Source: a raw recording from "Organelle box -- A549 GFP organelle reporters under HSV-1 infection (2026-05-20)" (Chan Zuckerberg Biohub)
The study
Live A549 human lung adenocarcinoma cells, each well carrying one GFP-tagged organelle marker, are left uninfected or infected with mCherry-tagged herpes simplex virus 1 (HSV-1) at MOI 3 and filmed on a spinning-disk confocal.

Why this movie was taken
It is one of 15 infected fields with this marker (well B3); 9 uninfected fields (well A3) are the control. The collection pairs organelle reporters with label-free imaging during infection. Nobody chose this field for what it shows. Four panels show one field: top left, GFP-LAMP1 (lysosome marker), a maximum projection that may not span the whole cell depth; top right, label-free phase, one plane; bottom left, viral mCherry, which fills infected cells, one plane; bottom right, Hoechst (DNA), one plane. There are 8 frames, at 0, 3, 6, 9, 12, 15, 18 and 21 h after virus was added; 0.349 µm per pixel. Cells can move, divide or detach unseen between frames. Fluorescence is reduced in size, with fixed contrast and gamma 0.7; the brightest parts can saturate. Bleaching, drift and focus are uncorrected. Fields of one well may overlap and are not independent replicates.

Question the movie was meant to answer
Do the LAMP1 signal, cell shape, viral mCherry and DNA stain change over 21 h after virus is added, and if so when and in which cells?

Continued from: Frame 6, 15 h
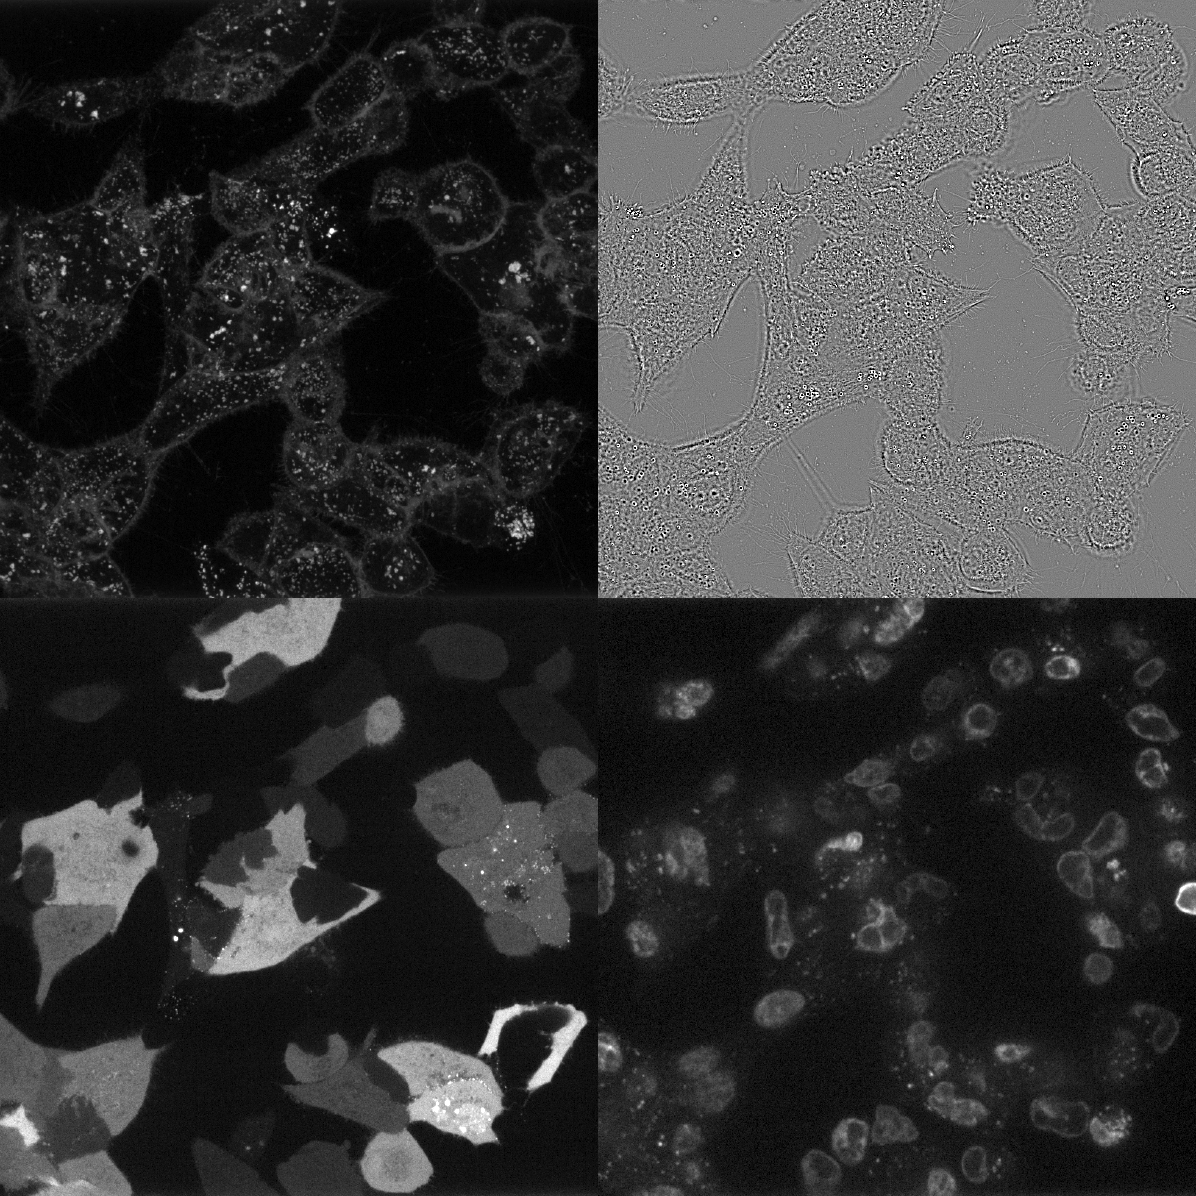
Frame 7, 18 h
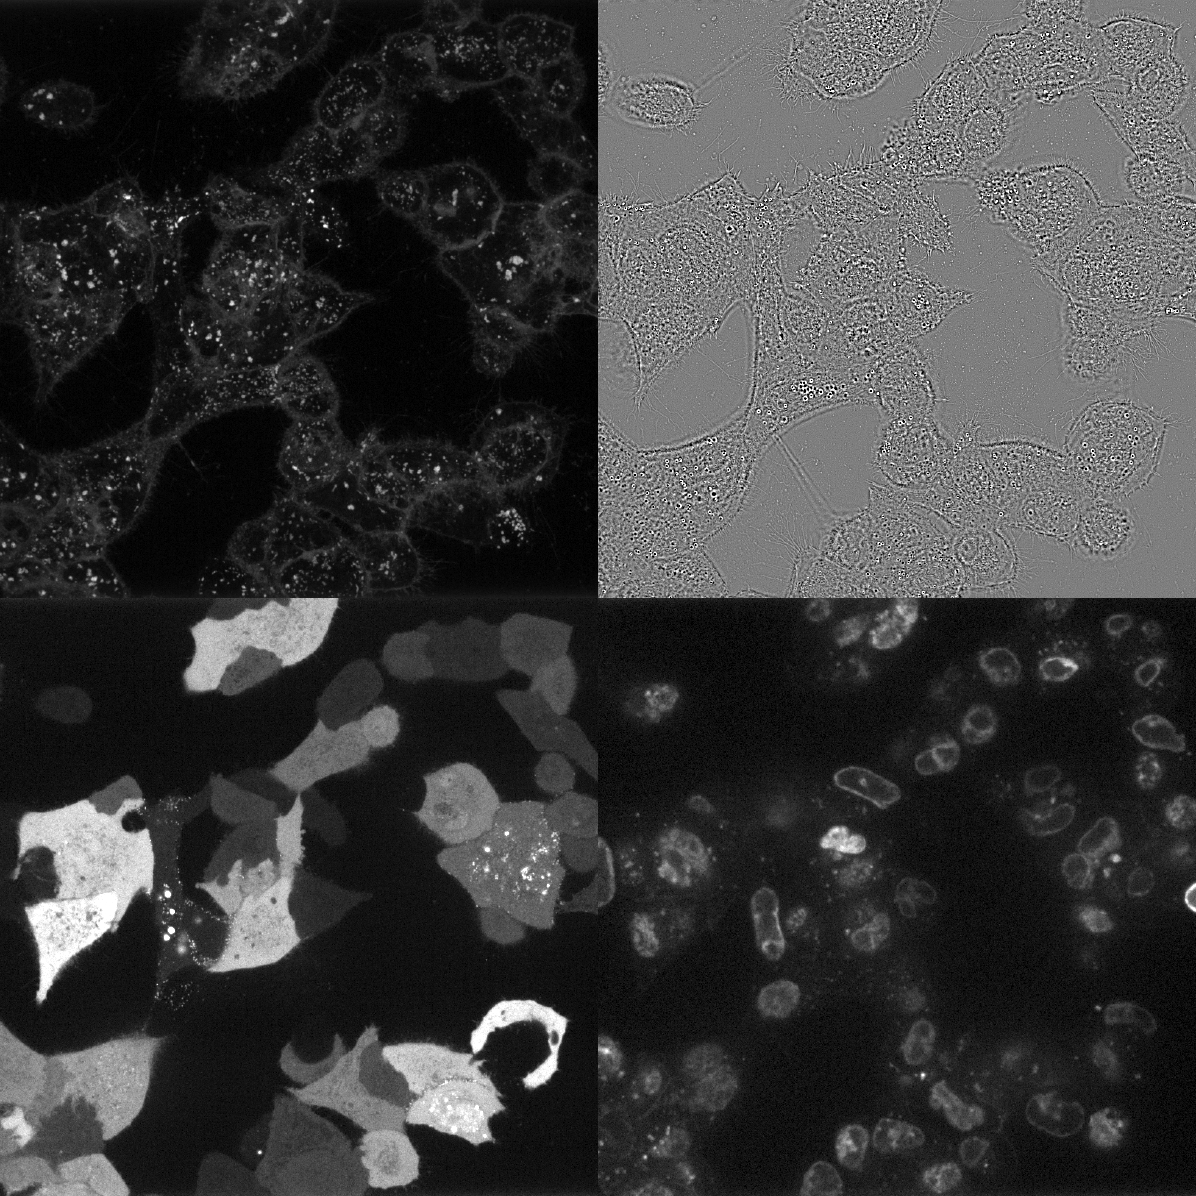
Later-responding cells are now joining the infection while some early ones approach a plateau. The wedge-shaped cell on the left has risen from moderate to near-saturating mCherry, and cells in the upper-right strand are clearly positive. The dark notch in the central cell now holds a faintly positive cell. This supports the overlapping-neighbour reading, as does the bright cell at the field's top edge, where the thin rim around one dark notch has filled in again. The brightest cell keeps its open arch around the LAMP1-outlined cell without losing reporter.

Specks have enlarged and multiplied in the right-hand cell and the dim elongated cell, and they also line a dark neighbour's border. Because the elongated cell's diffuse mCherry stays low, the specks are probably concentrated or engulfed reporter rather than simply high expression.

LAMP1 bodies look larger in the left and right-hand cells, suggesting lysosome fusion or swelling, yet puncta remain dispersed and keep falling in number. A hollow nucleus with a sharp DNA rim now stands out beside the upper strand in an area of only faint mCherry, so nuclear change need not await strong reporter. The condensed DNA in the central group is larger and brighter, as expected of a dying cell. Above the left group, a faintly positive cell has rounded, keeping only thin threads toward its former neighbour: retraction continues, but most cells remain attached.

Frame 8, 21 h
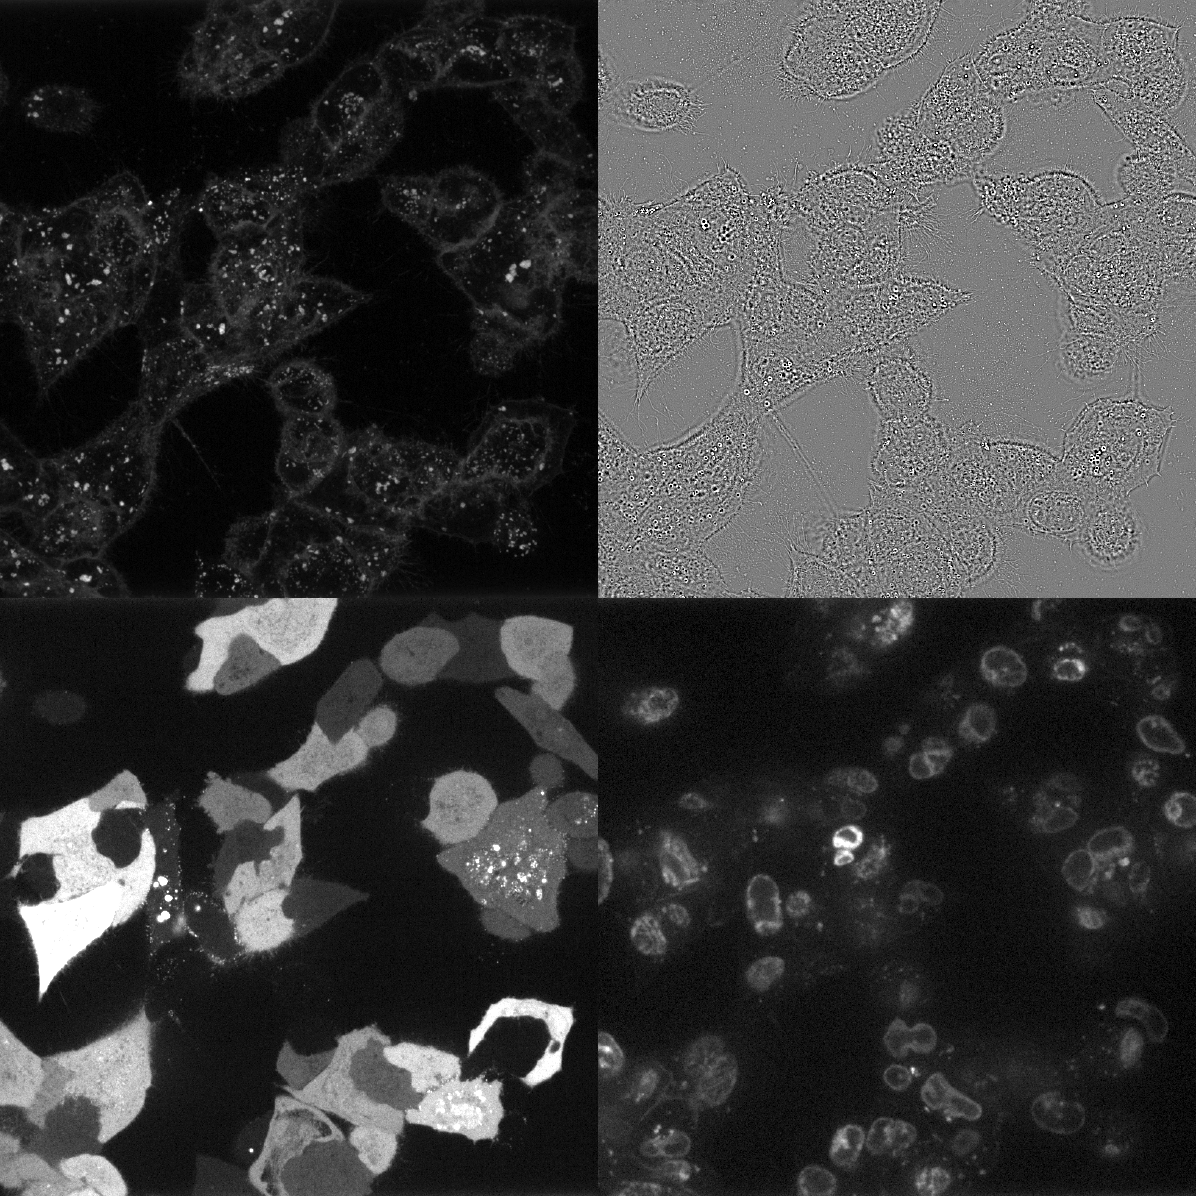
The infection ends the movie still out of step. Late cells keep accumulating viral protein: mCherry has risen in the upper-right strand and in the upper cell of the central group, while the left wedge cell is now saturated, so its further rise cannot be read. The isolated rounded cell stays faint, and a few cells remain dark. The left bright cell's small notch has become a large dark oval with cell material in it, again fitting an overlapping dark neighbour rather than leakage. One moderately positive cell below the central group has turned lacy, its reporter drawn into a rim and strands, perhaps by thinning, vacuoles or another overlap.

The condensed nucleus in the central group, already very bright at 18 h, has resolved into two compact, bright-rimmed bodies, suggesting apoptosis-like fragmentation. The rounded, LAMP1-packed cell has lost most visible DNA stain and its granules are dimmer, from degradation or a focus shift. Hollow nuclei persist widely.

Contraction continues locally, as the central bridge separates from the lower column of cells, but most cells stay attached. Specks remain prominent in the right-hand cell. Lysosomes have not collapsed toward the nucleus, but they are sparser and coarser: puncta per cell area are half the starting value. Uninfected fields keep theirs nearly steady and slightly smaller, which ties the loss and coarsening to the infected well.

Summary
HSV-1 reprograms each cell from its nucleus: viral genes are expressed, host DNA is displaced, and the cell loses its spread shape. In this A549 sheet the process was staggered. No cell showed mCherry at 0 or 3 h. Two were clearly positive and three barely so at 6 h, more than twenty at 12 h, and most by 21 h, fitting differences in virus dose and speed of infection, perhaps with some secondary spread. Gaps opened by 6 h (under 1% of the field), covered about 9% at 9 h and 22% at 12 h, then slowed to 36% by 21 h, leaving contracted but mostly attached strands joined by retraction fibres. Nuclei dimmed early. From 6 h in one cell, and widely from 12 h, they became hollow with a Hoechst rim, probably because viral replication compartments push host chromatin outward [PMC6832731]. Lysosomes began as many small, dispersed LAMP1 puncta; puncta per cell area then halved (71 to 36 per 1000 µm²), and from 12 to 15 h some cells held coarser bodies. They did not gather beside the nucleus, as reported in infected fibroblasts [PMC9262197]. A few cells probably died, one with a condensed, fragmenting nucleus at 15 to 21 h, but most remained in place.

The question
Largely answered, against three uninfected fields. Viral mCherry is clearest: absent at 0 and 3 h, first seen at 6 h, then rising asynchronously to saturation in some cells by 21 h; controls stay dark. Cell shape changes from 6 h, strongly by 9 to 12 h, in both bright and dark cells, whereas control cells close the gaps they began with. Hoechst falls to about half by 6 h and 40% by 9 h, in mCherry-dark cells too; control nuclei fade less and mostly later, so bleaching alone does not explain it, though dye loading may differ between wells. Rimmed nuclei, common at 12 to 21 h and not in controls, are the more convincing infection-linked change. LAMP1 puncta thin out and coarsen, while control puncta stay at about 50 to 55 per 1000 µm² and become slightly smaller. Host shutoff, fusion or loss from the imaged depth could each contribute. The control well began about half as dense, only one well per condition was seen, and three-hour gaps limit timing.

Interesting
1. Infected cells curve around dark ovals containing cell material (from 12 h). In the brightest lower-right cell, from 15 h, a crescent-shaped nucleus lies along a LAMP1-outlined, puncta-filled oval, with another nucleus apparently inside it at 21 h. This could be cell-in-cell invasion (entosis) or simple overlap; the top cell's refilled notch shows that at least some are transient. Confidence is low to moderate. Membrane-labelled z-stacks and ROCK inhibition, with uninfected controls, would test it.

2. mCherry specks grow in the dim elongated cell, whose nucleus is rimmed, and in the right-hand cell. There the large LAMP1 bodies coincide with DNA fragments, suggesting engulfed debris, but the specks lie apart from them. The specks are therefore probably not in LAMP1-bright lysosomes; aggregates, viral assemblies or other vesicles remain possible. Confidence is moderate for the accumulation and separation, low for the cause. Mixing mCherry-infected cells with differently labelled neighbours, plus capsid staining and lysosome inhibitors, would help.

3. Retraction spreads while many cells bordering the gaps are still mCherry-dark (6 to 9 h). Early infection or signals from neighbours could cause it; imaging stress alone is unlikely, since uninfected cells filmed alike keep spreading. Confidence is high for the timing, low for the cause. UV-inactivated virus, conditioned medium and an immediate-early reporter would help.

4. The lower-right speckled cell, among the first with a hollow nucleus, is nearly empty of LAMP1 puncta by 9 h beside well-filled neighbours. Advanced infection may deplete lysosomes, or the cell may have started with weak reporter. Confidence is low from one cell. Endogenous LAMP1 staining and an acidity dye would separate these.

